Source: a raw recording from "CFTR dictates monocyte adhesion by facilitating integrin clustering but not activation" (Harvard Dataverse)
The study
The authors ask what the chloride channel CFTR, mutated in cystic fibrosis, does in monocyte adhesion. Flow-chamber recordings were made on three days, with or without the chemokine CCL2 and with 0, 10 or 50 uM CFTR inhibitor.

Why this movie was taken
It is one field of the CCL2 plus 50 uM inhibitor condition; 'Rolling' names the assay, not what each cell does. The monocytes' source is not recorded for this assay (other folders use human blood monocytes). The paper describes a chamber coated with P-selectin and ICAM-1. Inhibitor compound and timing, shear stress and time since flow began are unknown; no addition during the movie is recorded. Greyscale is transmitted light with DIC-like relief; nothing is fluorescently labelled, so integrins cannot be seen. Single panel, 512 x 512 px, about 0.97 um per pixel (inferred). Flow is inferred to run right to left; dark bands at top or bottom appear to be channel walls. 200 frames, 0.3 s apart, 0 to 59.7 s (every third raw frame; rate from the authors' sheets), fixed contrast, no registration or shading correction. Cell density differs between fields.

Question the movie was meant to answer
How do monocytes given CCL2 and 50 uM CFTR inhibitor move along or stay on the coated surface under flow?

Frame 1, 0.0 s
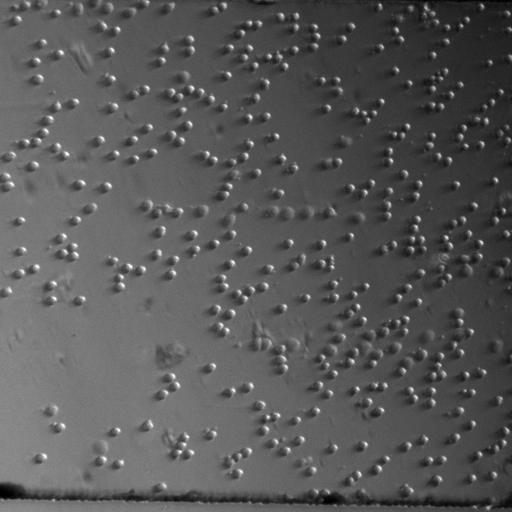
Monocytes are being filmed on a surface that stands in for inflamed vessel wall. In such assays, PSGL-1 on the microvilli forms short-lived bonds with P-selectin, and a cell rolls as bonds break at its rear and form at its front. CCL2, through the Gi-coupled receptor CCR2, normally triggers integrins such as LFA-1 to extend, gain affinity for ICAM-1 and cluster, turning rolling into arrest. Earlier work links loss of CFTR in monocytes to poor chemokine-triggered adhesion, and recent work puts the fault in integrin clustering rather than activation (PMC13685610). The test here is whether cells given CCL2 and 50 uM inhibitor keep rolling, let go or still stop; selectin capture itself need not depend on CFTR.

Several hundred cells already occupy the surface, so capture or settling has gone well before this frame. They are more crowded toward the presumed upstream side. Most are compact and round, without obvious spreading or a leading edge, which fits either rolling or recent arrest. Many sit in short chains and small clusters, perhaps because bound cells slow or capture passing neighbours, though chance crowding could contribute. A few larger, softer-edged cells are probably out of focus, or swollen or damaged. One frame cannot separate rolling from firm adhesion; displacement over the next seconds will.

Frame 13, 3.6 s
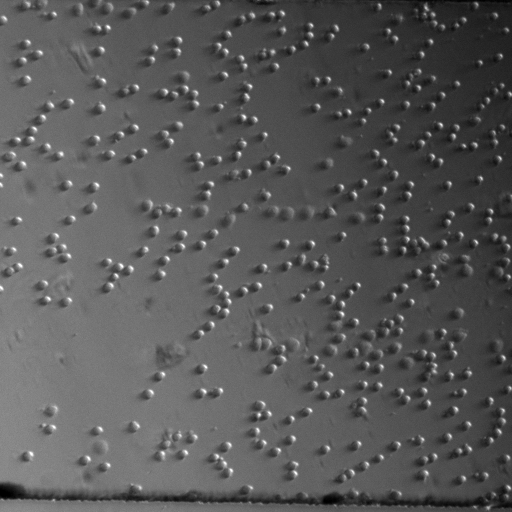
Most monocytes are rolling rather than arrested: across the field, compact round cells creep steadily downstream, which supports the inferred flow direction. Many cover about 5 to 18 µm in 3.6 s, roughly 1.5 to 5 µm/s, and some near the channel wall go faster. Such slow travel suggests brakes by repeated bond turnover, presumably PSGL-1 on P-selectin, although shear stress is unknown. Neighbours move unequally, so several chains and clusters rearrange, suggesting that many are loose groupings of individually rolling cells.

A minority stays put, including most of the larger, softer-edged cells and a few compact ones. The earlier out-of-focus explanation alone now looks weaker for those larger cells; they are more likely attached and flattened, or damaged and stuck. Even with CCL2, most cells have therefore not stopped, consistent with selectin capture persisting while integrin-mediated arrest is weak. Attributing that to CFTR inhibition requires the uninhibited CCL2 fields.

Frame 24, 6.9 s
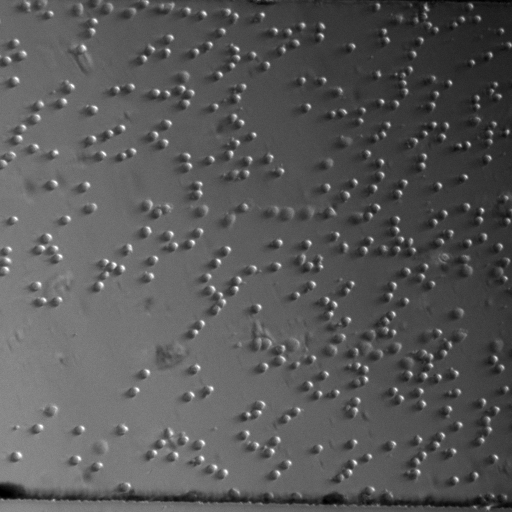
Most monocytes keep rolling, with no sign of a general switch to arrest. Many advance another 4 to 18 µm in 3.3 s, about the same 1 to 5 µm/s as before. Steady creep over nearly 7 s fits continual renewal of short-lived bonds, probably PSGL-1 on P-selectin, although the frames resolve travel better than cell rotation.

Adhesion also varies from moment to moment. One monocyte on the downstream side hardly moves until 4.2 s, jumps roughly 20 µm by 5.4 s, then slows again. It may have lost its tethers and been recaptured, with a rear tether snapping as one possible cause. Another monocyte reaches a stationary cluster by about 4.8 s, rides over it, appears at its downstream end at 6.0 s and is gone by 6.3 s. The cluster's own cells do not move. Stuck cells can therefore delay a roller for a second or so without holding it, probably because a cell lifted onto its neighbours has few bonds left to the coating. The large, soft-edged cells and a few compact ones remain fixed, strengthening the case that they are firmly attached or stuck. Counting every stationary cell as integrin-arrested would therefore be unsafe.

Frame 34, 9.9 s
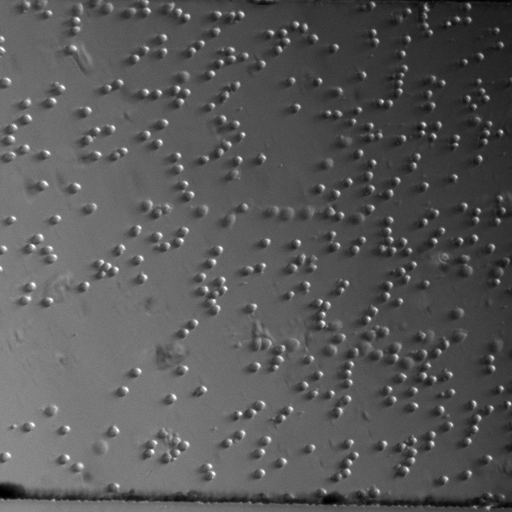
Rolling continues to dominate, and the unequal braking of neighbouring monocytes is now building and dissolving clusters. Most compact cells advance about 4 to 13 µm in 3 s, so none of the slowing expected from a spreading wave of integrin arrest appears.

Near the lower channel wall, the leading cells of a loose group creep only a few micrometres while those behind travel 10 µm or more, packing the group into a tight ring. Slower cells probably hold more or longer-lived bonds, presumably PSGL-1 on P-selectin, and faster ones catch up; local flow disturbance could contribute. Contact does not necessarily trap a cell: one monocyte slides past a nearly stalled neighbour, and another pulls away from a small stationary cluster.

Between 8.4 and 9.0 s a compact cell slides about 15 µm off a soft-edged cell it had been covering. The soft cell was already at that spot at 0.0 s and does not move, so it was uncovered, with no need for sudden swelling or rupture. The other large, soft-edged cells also remain fixed.

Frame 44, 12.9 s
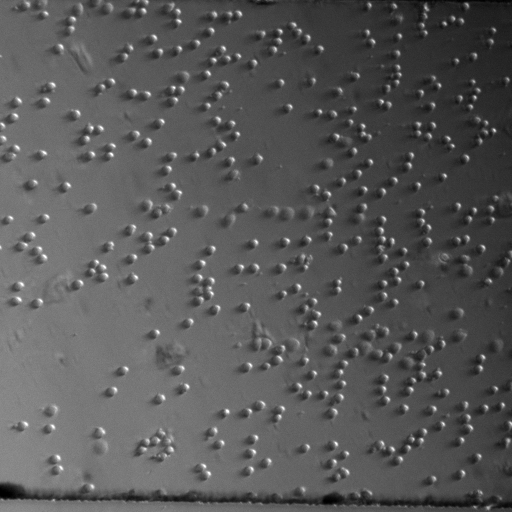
Most monocytes are still rolling at nearly 13 s, and one arrest-like cell now stands out from them. This compact cell on the downstream side has kept its place since the first frame, while open-surface neighbours have advanced about 9 to 11 µm in the last 3 s alone. It touches no other cell, so obstruction is unlikely. It could be held by high-affinity LFA-1 on ICAM-1, by unusually many selectin bonds, or by nonspecific sticking. Because it was already fixed when filming began, the movie does not show it stopping.

Braking still differs from cell to cell. In one adjacent pair, the leader pulls roughly 28 µm ahead while its partner moves about 5 µm, suggesting a temporary loss of tethers. The ring near the lower wall tightens further: its front moves about 7 µm and its rear about 15 µm, so the packed cells still roll.

Right beside that wall, some cells cover 22 to 26 µm. Shear normally falls toward a side wall, so these cells probably have weaker braking, perhaps on sparser coating. The large, soft-edged cells remain fixed.

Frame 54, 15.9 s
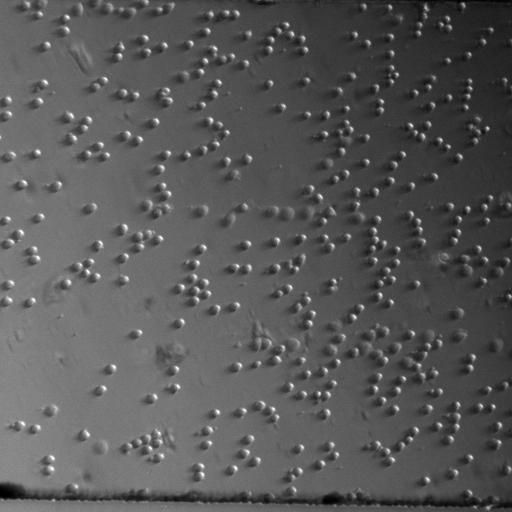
Rolling still predominates, most compact monocytes advancing roughly 5 to 15 µm in 3 s, and the crowded group near the lower wall now starts to open. Its front cell moves about 15 µm while the rearmost moves about 12 µm, reversing the earlier packing. As these cells pass, they uncover a fixed, streaky patch, perhaps cell residue. This qualifies the earlier explanation: the patch may have held cells up or disturbed local flow, rather than only differences in bond number.

Contacts also steer cells. On the downstream side, a trailing monocyte catches a slower neighbour and pivots around it, shifting about 9 µm across the flow, so pushing by neighbours adds to bond-by-bond rolling.

The isolated arrest-like cell holds its place for another 3 s, making a brief pause less likely. A few other compact cells also stay fixed, including one in midfield whose upstream neighbour approaches by about 10 µm. Stable adhesion therefore occurs, but immobility cannot identify LFA-1 as its cause.

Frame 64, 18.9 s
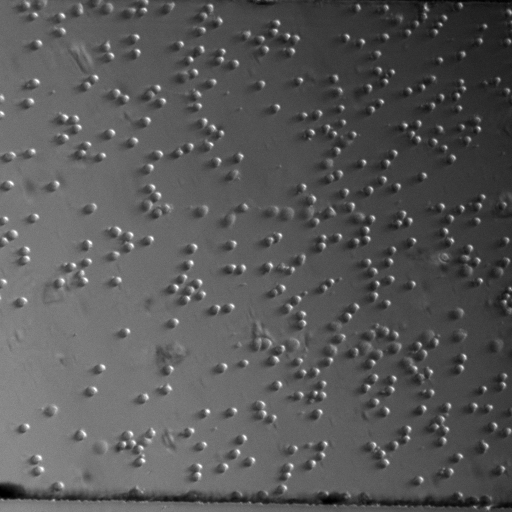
Most monocytes keep rolling, usually advancing about 5 to 14 µm in 3 s, but one seems to lose its hold on the surface. In a small group just downstream of midfield, a faint cell squeezed between neighbours covers about 17 µm by 16.5 s and a similar distance in the next 0.3 s, passing the leader. By 17.4 s it is gone from the group, and none of the cells nearby matches it. It probably broke its last tethers and was swept away. If it had been riding partly on its neighbours, it would have had few bonds to the coating. The five cells left behind continue slowly, so this was a single failure of adhesion.

Near the lower wall, the formerly packed cells have moved clear of the fixed streaky patch, so any hold it had on them was temporary. The isolated compact cell remains in place, now the best example of stable adhesion, though its mechanism is still hidden.

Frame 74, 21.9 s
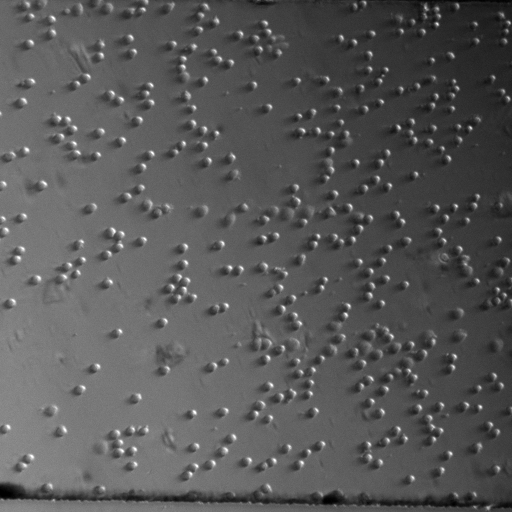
Most monocytes still roll, many advancing about 5 to 12 µm in 3 s, and this interval shows how abruptly one can break free and be braked again. Two compact cells creep beside a fixed cluster on the downstream side until 20.4 s. By 21.0 s one has slipped roughly 20 µm, opening a gap between them, but it creeps only about 3 µm in the next 0.9 s. It probably lost tethers or a hold on its neighbours, then formed new bonds, presumably PSGL-1 on P-selectin. Rebraking argues that selectin capture still works, and the fixed cluster did not hold these passing cells.

In a rolling group nearer the upper wall, two compact trailing cells are crisp at 21.6 s and by 21.9 s are replaced by a faint, lobed smear reaching toward the cells ahead. Both have probably just let go and are blurred by fast movement; a change this sudden is less easily explained by spreading.

The isolated arrest-like cell has not moved since the first frame, so its adhesion has lasted at least about 22 s.

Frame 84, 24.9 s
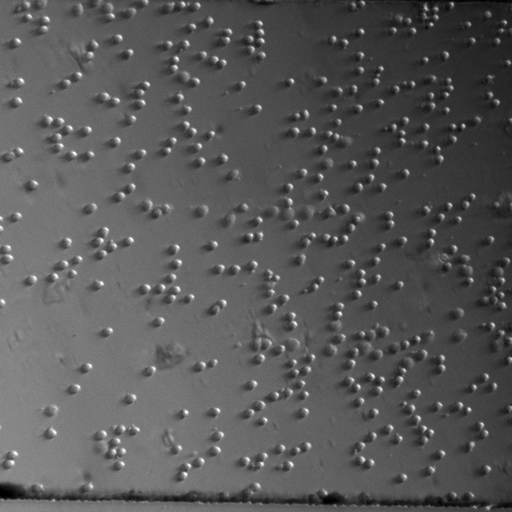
Most monocytes still roll, usually gaining about 4 to 12 µm in 3 s, so the balance between rolling and arrest has not visibly shifted. Braking remains individual: in a downstream cluster in midfield, the rear cell slips past its companions, covering about 20 µm, mostly between 23.7 and 24.3 s, while they creep 5 to 7 µm. It ends at the front of the cluster and slows there, consistent with losing tethers or cell-cell contact and forming new selectin bonds.

Close by, one compact monocyte barely moves and its follower closes in and settles against it. The first is held by the surface, at least briefly; the second may simply be blocked.

The lobed smear near the upper wall lasts only one frame. By 22.2 s compact cells lie about 30 µm farther on, pressed among slower members of the group. The two trailing cells had therefore slipped and been caught again, by fresh bonds or by their neighbours.

The isolated arrest-like cell has now held since the first frame, about 25 s.

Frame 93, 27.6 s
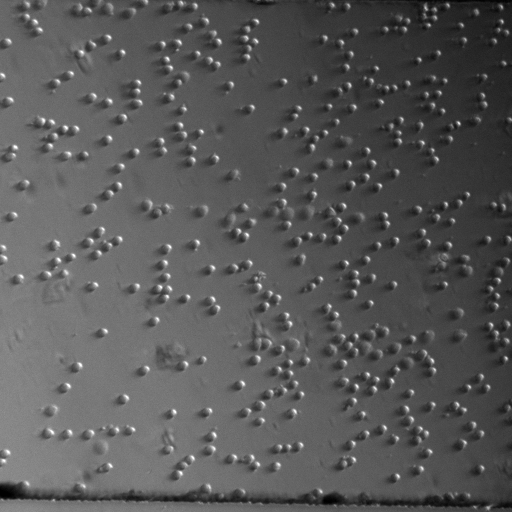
Rolling still predominates, with many monocytes advancing about 4 to 12 µm in 2.7 s, but a crowded group near the lower wall partly loses its hold. The group is still packed around a fixed, soft-edged cell at 25.8 s. By 26.4 s it has opened into a loose row: one or two members have skipped some 25 to 35 µm downstream, and about three compact cells are gone, with no obvious match farther down. They were probably swept off. Cells pressed against one another may share few bonds with the coating, so one release could dislodge its neighbours, although a local flow disturbance could do the same.

The cells that skipped then slow again, consistent with fresh selectin bonds. The soft-edged cell, now exposed, has not moved. It may have held this group up, so its crowding need not mean chemokine-triggered arrest.

The isolated arrest-like cell has now held since the first frame, about 28 s, while nearby cells keep rolling.

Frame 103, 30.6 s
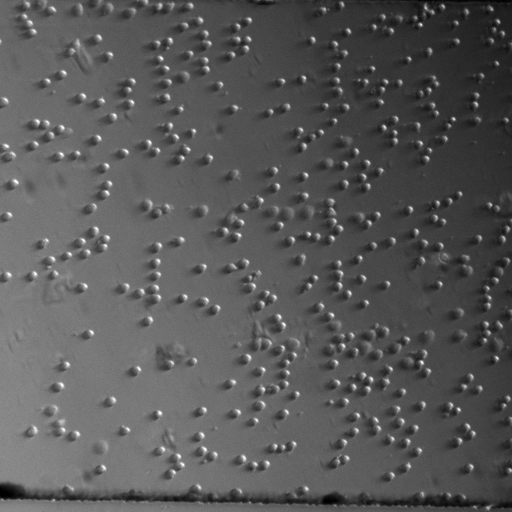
Most monocytes are still rolling, gaining about 4 to 13 µm in 3 s, while a few let go abruptly and are caught leaving. Near the lower wall a cell detaches after 30.0 s and shows as a soft, smeared body about 20 µm farther downstream at 30.3 s and another 20 µm on at 30.6 s. That is roughly 70 µm/s, some thirty times rolling speed, so its blur comes from a cell carried by the flow, not from swelling. In an upstream pair above midfield, one cell dims at 30.0 s and a faint body lies against the next cell, some 45 µm downstream, at 30.3 s; by 30.6 s it too is gone.

In a downstream chain above midfield, the trailing cell is compact as it rolls until 30.3 s. By 30.6 s a faint, soft body lies where it should be, its neighbours unchanged. This is probably the same kind of release, its last P-selectin tethers failing, though one frame cannot exclude damage.

The isolated arrest-like cell has held since the first frame, about 31 s. Just upstream, a follower gains roughly 10 µm against its leader's 4 µm and swings alongside it, showing unequal braking close to a firmly held cell.

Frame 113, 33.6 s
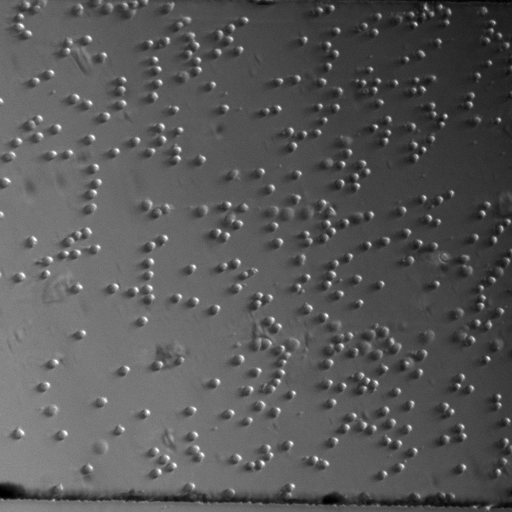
Rolling remains the main behaviour, most monocytes gaining about 4 to 15 µm in 3 s, and neighbours still help set each cell's path. In a downstream cluster just above midfield, a trailing monocyte threads between slower cells, covering roughly 27 µm while they advance 7 to 10 µm. Its fastest stretch falls between 31.5 and 32.1 s; then it slows and stays lined up with two of them. Brief tether loss followed by new selectin bonds is probable, although the neighbours themselves may also brake it.

The faint body in the chain above midfield is gone by 30.9 s, so that cell was released. The one near the lower wall slows beside a compact neighbour at 30.9 s, looking crisp again, then moves on; by 32.1 s both it and that neighbour have left. A loose cell can thus be checked for an instant by contact, and may dislodge the cell it strikes.

The isolated arrest-like cell has now held since the first frame, about 34 s, while monocytes beside it roll past, about 14 µm away, without stopping or dislodging it.

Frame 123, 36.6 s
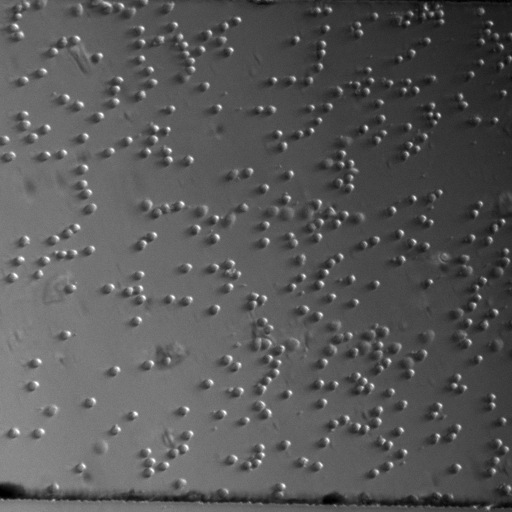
Most monocytes keep rolling, commonly gaining 5 to 13 µm in 3 s, and two slips show a lost hold being braked again. In the lower half, a trailing compact cell skips about 10 µm between 35.7 and 36.0 s, drifting slightly across the flow, then slows as it closes on its leader, which has crept steadily. It probably lost tethers, then regained P-selectin bonds or was checked by its neighbour. Nearer midfield, an irregular, granular body with a compact companion holds back until 34.8 s, then closes up against the cells ahead by 35.1 s. The granular body may be a damaged cell or debris stuck to the companion.

Another release is not visibly recaptured: a compact cell leaves a vertical chain between 35.1 and 35.4 s with no certain match downstream, while its chain-mates keep creeping. Two others roll across a fixed residue-like patch, which evidently does not stop them.

The isolated arrest-like cell has now held since the first frame, about 37 s.

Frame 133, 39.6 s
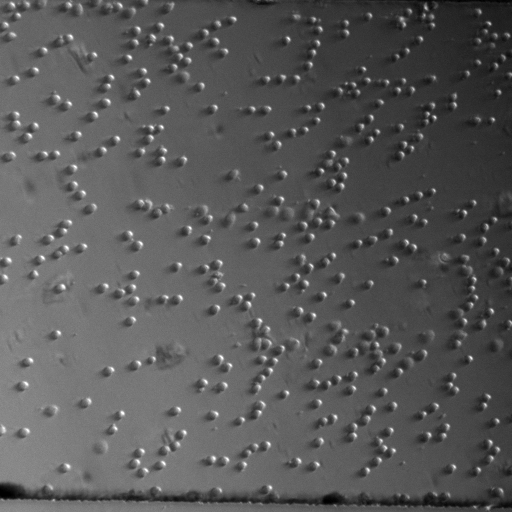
Most monocytes are still rolling, typically gaining about 4 to 12 µm in 3 s, and one compact cluster gives way suddenly. In the lower half, four touching cells creep together until about 38.1 s. By 39.0 s they have opened out: one joins the pair just ahead to form a row, two lag behind, and the fourth has no clear match. It was probably swept off when its few bonds to P-selectin, or its hold on neighbours, failed. Those left behind stay slow, so the coating still brakes them.

The irregular, granular body travels about 18 µm in midfield and changes shape as it swings between two rolling cells. That fits debris or a damaged cell tumbling along with them, rather than a spread, integrin-arrested cell.

Near the upper wall, a rolling group moves off a larger soft-edged cell it had partly covered. That cell has sat at the same spot since the first frame, so it is attached or stuck.

The isolated arrest-like cell has held since the first frame, about 40 s, and another compact midfield cell also stays fixed while its neighbours roll. Stable adhesion remains the exception.

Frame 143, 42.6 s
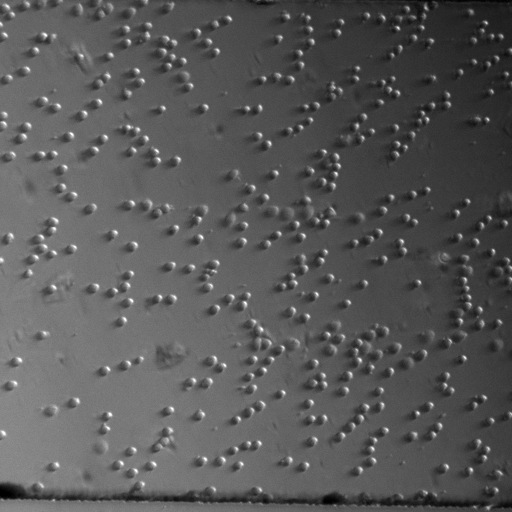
Most monocytes keep rolling, many gaining about 4 to 14 µm in 3 s, and this interval again shows soft-edged cells being uncovered. In a small row just downstream of midfield, a compact cell overlaps a softer one at first, then rolls about 13 µm clear, leaving it in place. The soft cell was therefore partly hidden by its neighbour and needs no sudden swelling to explain its appearance. The soft-edged cell near the upper wall also holds still while adjacent cells roll on, as expected for an attached or stuck cell.

In a group farther downstream, one of a touching pair slips past its partner by roughly 10 µm before 40.2 s, then slows to about 4 or 5 µm/s, consistent with lost and renewed P-selectin bonds.

The isolated arrest-like cell has held since the first frame, about 43 s; two nearby monocytes creep 9 to 10 µm meanwhile. Long-lived adhesion is possible here but is not spreading.

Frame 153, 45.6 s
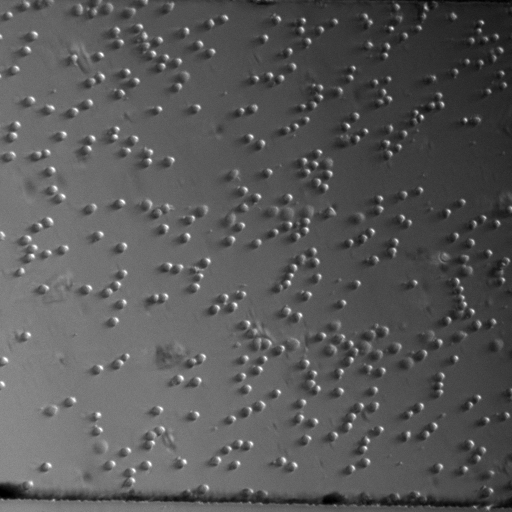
Most monocytes still roll, many gaining about 5 to 14 µm in 3 s, and their contacts keep breaking and re-forming without producing lasting arrest. On the downstream side, a trailing cell in a chain slips about 20 µm and swings beneath its leader, which advances about 9 µm. The turn happens mainly between 43.2 and 44.1 s; the pair then creeps together, consistent with lost and renewed P-selectin bonds while the leader steers its path.

A column just above midfield opens abruptly into a ring between 44.1 and 44.7 s. At least one member probably skipped 20 to 30 µm, although close packing makes identities uncertain. A soft-edged cell now lies uncovered in the ring. It has been fixed at that spot since well before the column arrived, so the column had probably piled up against it and then broke past.

Near the lower wall, three cells roll off a streaky patch, so it did not hold them. The isolated arrest-like cell has held since the first frame, about 46 s, and another compact cell near the downstream edge also stays fixed. Without integrin readout, neither can be assigned to LFA-1.

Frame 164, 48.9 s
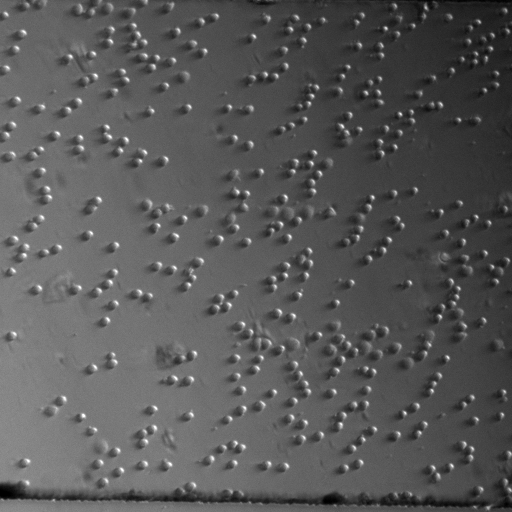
Most monocytes still roll, usually gaining about 4 to 14 µm in 3.3 s, and neighbouring cells again show very unequal braking. In an isolated downstream pair just below midfield, the trailing cell swings around its leader and passes it, mainly between about 46.8 and 47.7 s. It covers roughly 28 µm against the leader's 5 µm, then slows just ahead and stays close. Flow probably pivoted it around a better-tethered partner as its own bonds failed, with new P-selectin bonds or the contact itself braking it afterward.

Close by, four loosely grouped cells draw together because the front one does not move while the others creep about 4 to 7 µm toward it. This shows how one firmly held cell can seed a cluster without its followers arresting.

Another pair rolls about 10 µm onto a fixed residue-like patch without stopping. The long-held arrest-like cell keeps its place, about 49 s since the first frame, although a roller catches up with it by about 47 s and creeps over its upstream side. Stable adhesion remains the exception.

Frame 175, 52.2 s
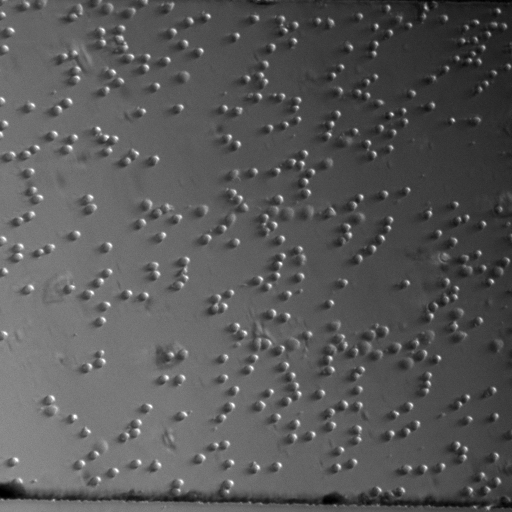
Rolling still dominates at 52 s, most monocytes gaining about 4 to 14 µm in 3.3 s. In a cluster just below midfield, one compact cell hardly advances until 50.1 s, slips about 12 µm by 50.4 s, then continues more slowly, about 26 µm in all. It leaves a soft-edged cell more exposed behind it. That soft cell stays put, so it was probably attached and partly hidden, and the passing monocyte may have lost a hold on it as well as P-selectin tethers.

A compact chain above midfield breaks up, and at least one member probably skips about 40 µm, although identities are uncertain.

The fixed front cell of the four-cell group still does not move, and its followers have crept close against it. The pair on the residue-like patch rolls another 10 µm across it, so that material gives no lasting grip.

The arrest-like cell has now held since the first frame, about 52 s, with a roller pressed against it; another fixed cell at the downstream edge holds while two monocytes approach. Neither hold has spread to neighbours.

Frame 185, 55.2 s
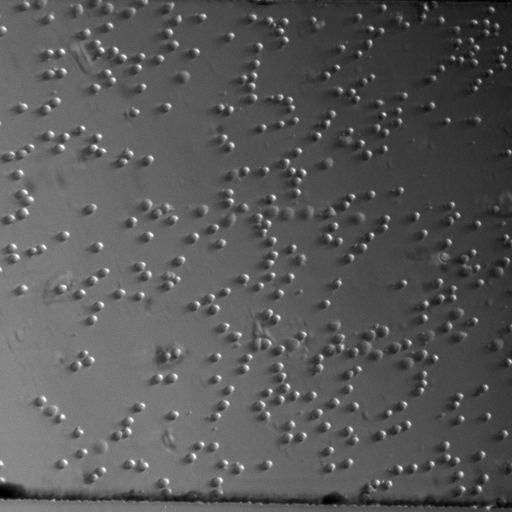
Most monocytes keep rolling, usually gaining about 3 to 13 µm in 3 s, and the four-cell group that had stacked up behind a fixed cell now opens. It stays compact until 53.7 s. At 54.0 s one follower overlaps the leader, and by 54.3 s it lies about 20 µm farther on, where it slows again. The leader has not left its spot, so the follower slid over or past a cell still held by the coating. This crowding did not become group arrest, and the renewed braking fits fresh P-selectin bonds.

Near the lower wall, compact cells roll 9 to 12 µm clear of two fixed soft-edged cells, so contact with these stuck cells gives no lasting grip.

The arrest-like cell has held since the first frame, about 55 s, even as the compact monocyte that had rolled up against it turns faint at 53.1 s and is gone by 53.4 s, with no certain match downstream. Its stronger adhesion, whatever the receptor, is not shared by its neighbour.

